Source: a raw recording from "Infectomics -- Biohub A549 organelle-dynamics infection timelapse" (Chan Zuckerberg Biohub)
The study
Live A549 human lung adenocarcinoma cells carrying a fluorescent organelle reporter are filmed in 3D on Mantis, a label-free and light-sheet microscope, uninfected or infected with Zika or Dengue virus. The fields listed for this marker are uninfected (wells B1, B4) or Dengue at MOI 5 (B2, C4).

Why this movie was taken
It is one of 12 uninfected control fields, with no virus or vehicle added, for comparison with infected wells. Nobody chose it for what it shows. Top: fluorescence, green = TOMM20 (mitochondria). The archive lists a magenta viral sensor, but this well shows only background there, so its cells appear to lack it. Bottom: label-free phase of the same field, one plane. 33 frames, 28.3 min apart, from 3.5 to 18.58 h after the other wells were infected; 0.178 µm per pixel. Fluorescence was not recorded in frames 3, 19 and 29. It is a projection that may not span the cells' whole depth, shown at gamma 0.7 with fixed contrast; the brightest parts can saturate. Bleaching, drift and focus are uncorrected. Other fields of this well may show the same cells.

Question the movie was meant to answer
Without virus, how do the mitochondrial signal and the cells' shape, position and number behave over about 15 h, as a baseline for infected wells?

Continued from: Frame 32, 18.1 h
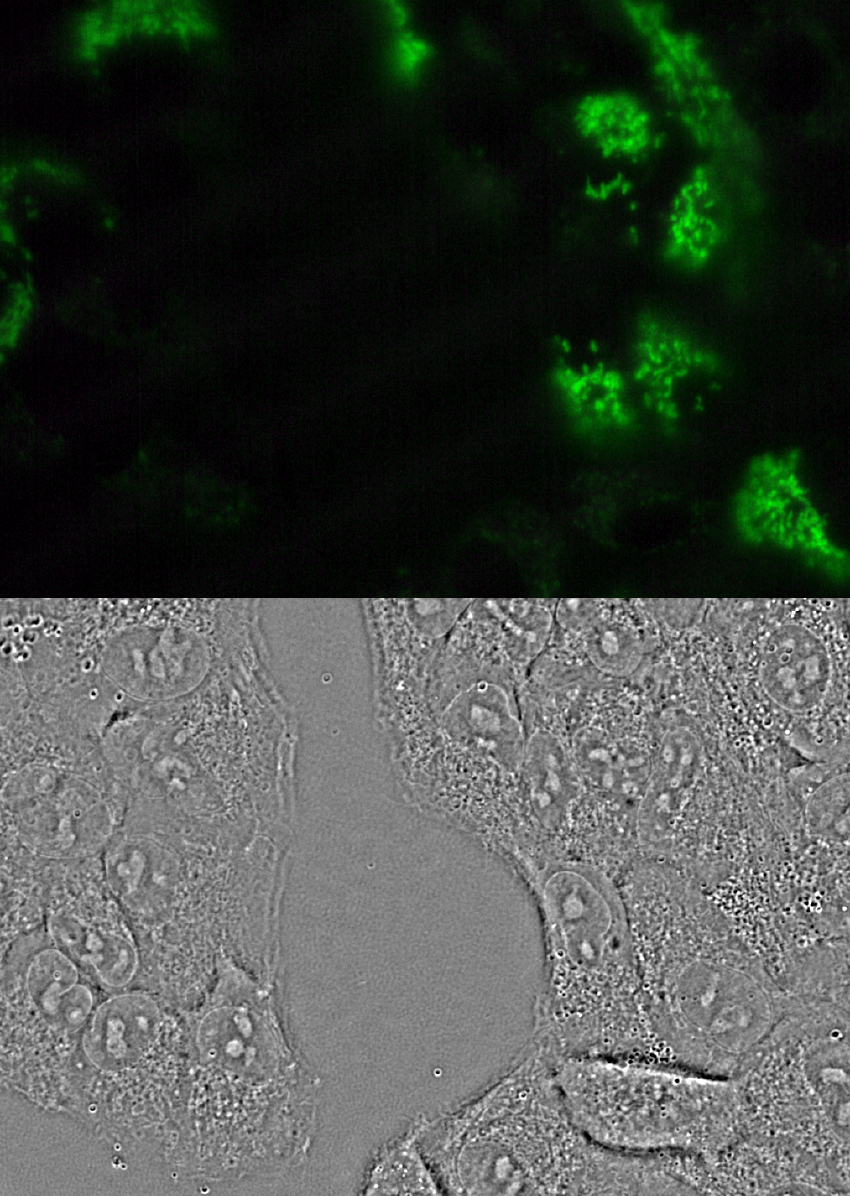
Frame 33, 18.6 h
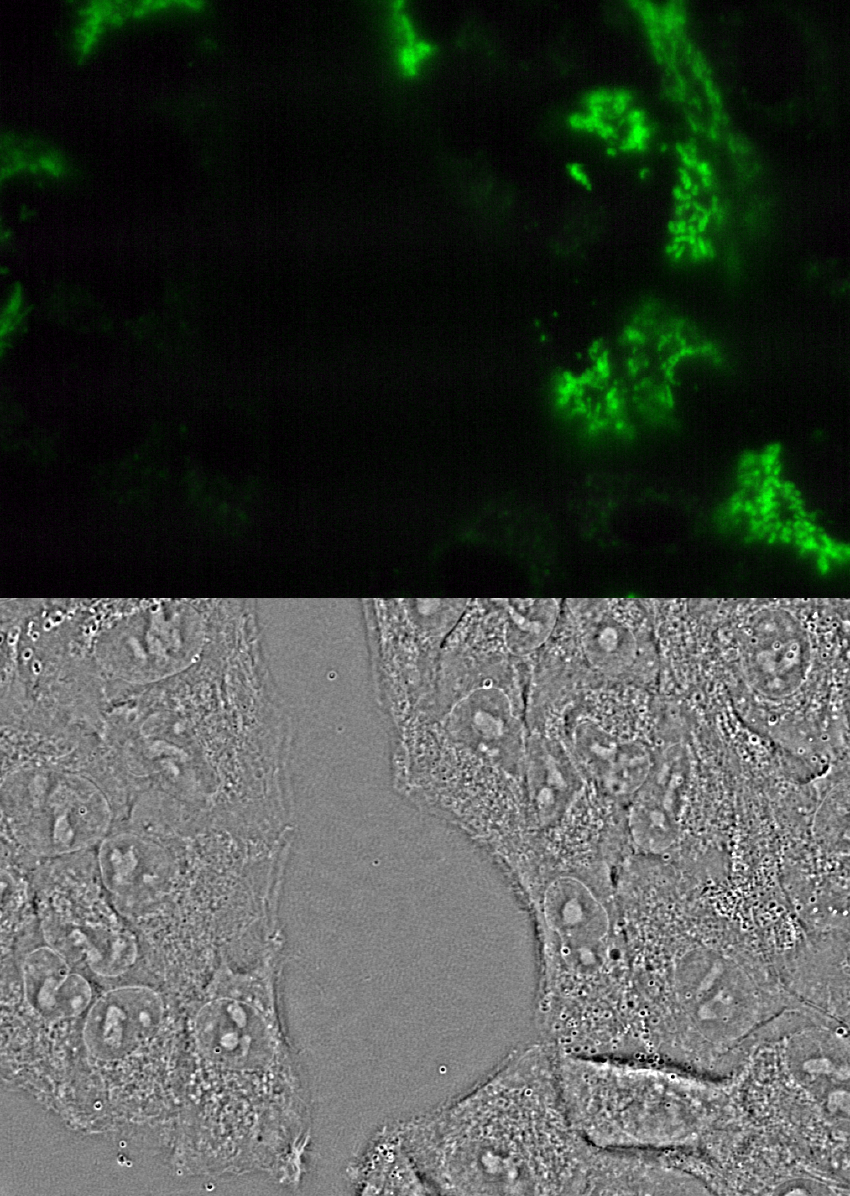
The newest daughters keep the mitochondrial polarity they set up after division. The upper one's TOMM20 stays as a cap beside its nucleus, and the pieces left across that nucleus reduce mostly to one short clump. The lower one's cluster lengthens slightly along its nucleus. Continued microtubule transport probably does both, though many mitochondria remain short, so refusion is incomplete or poorly resolved.

By the gap, the older edge pair differ: the lower sister's scattered mitochondria gather into threads curving along its nucleus, while those of the upper one, whose arm spans the gap, stay near the junction. Their sets now almost touch, so the boundary is unclear. The margin below advances a few micrometres as the left island's lower lamella retracts into a ruffled tuft.

The contracted cell below stays elongated, so mitotic rounding looks less likely but is not excluded.

Over 15 h, this control field shows seven divisions and perhaps an eighth at its left border, no clear death, and mitochondrial rearrangements tied to mitosis, shape and polarity, a range infected cells must exceed.

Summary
These uninfected A549 epithelial cells keep growing, dividing and crawling while their mitochondria, marked by TOMM20, follow cell shape and the cell cycle. Spread interphase cells hold them in perinuclear arcs, caps or threads. Seven cells divide in view: one in the left island at 4.4–4.9 h, three in the right at about 5.4–7.3 h, two in the left at about 13.4–15.8 h, and the bright right-hand cell at 16.7–17.2 h. A cell cut off by the left border may divide at about 10.1 h. Each rounds or contracts, splits and respreads, typically within one to two hours.

In the two brightly labelled divisions, mitochondria appear as mostly short pieces around both daughters, then gather into dense clusters beside the nuclei. Mitotic Drp1 activity, known from other cells [PMC8595210], probably contributes to the fragmentation, and microtubule transport to the clustering.

Between divisions, margins protrude, ruffle and retract reversibly, consistent with competition between actin-driven protrusion and actomyosin contraction. From 11.5 h the right island joins the cells below, and by 18.6 h a smooth concave edge bounds the remaining gap. Open substrate falls from roughly a third of the field to about a fifth.

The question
The movie answers this partly. Without virus, cell number rises through seven visible divisions, no cell clearly dies, and the islands keep their contacts while extending into the gap (3.5, 5.4, 6.8, 14.8 and 18.6 h). TOMM20 remains detectable in bright cells to the end, but its arrangement varies widely: fragments at mitosis (6.8 h), caps (14.8 h), and clusters or threads (18.6 h). Short or perinuclear mitochondria alone therefore cannot indicate infection.

Brightness trends are unresolved because expression is uneven, focus varies (strongly at 5.4 h), bleaching is uncorrected, and projection may miss depth. The background also drops abruptly between 12.5 and 12.9 h, here and in another field of this well, so that step comes from acquisition. Most cells are too dim to judge, including those in all left-island divisions. One field also cannot show variation between wells.

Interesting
1. Daughters place mitochondria asymmetrically: toward the free edge after the 6.8 h division, and broadly away from the sister after 17.2 h. Inherited centrosome position could set this, or reattachment and crowding could. I am moderately sure of the pattern, but it rests on two divisions. Centrosome and microtubule labels, with brief nocodazole after mitosis, would test it.

2. The bright cell's mitochondrial cap opens into an incomplete ring by 16.2 h, before rounding. Polarity may relax as the cell enters mitosis. Confidence is low: this is one cell, and nuclear movement or depth could mimic it. A cell-cycle reporter with full-depth imaging, with and without CDK1 inhibition, would help.

3. The left bottom-edge cell is heavily blebbed at 3.5 h, smoother by 8.7 h, beaded at 12.9 h, contracted and smooth at 13.9 h, and beaded again at 14.8 h, without dying or dividing. Blebbing may be reversible cortical contractility, so it could be mistaken for viral damage. I am fairly sure of survival, less of cause. Myosin inhibition and a caspase reporter would separate contractility from apoptosis.

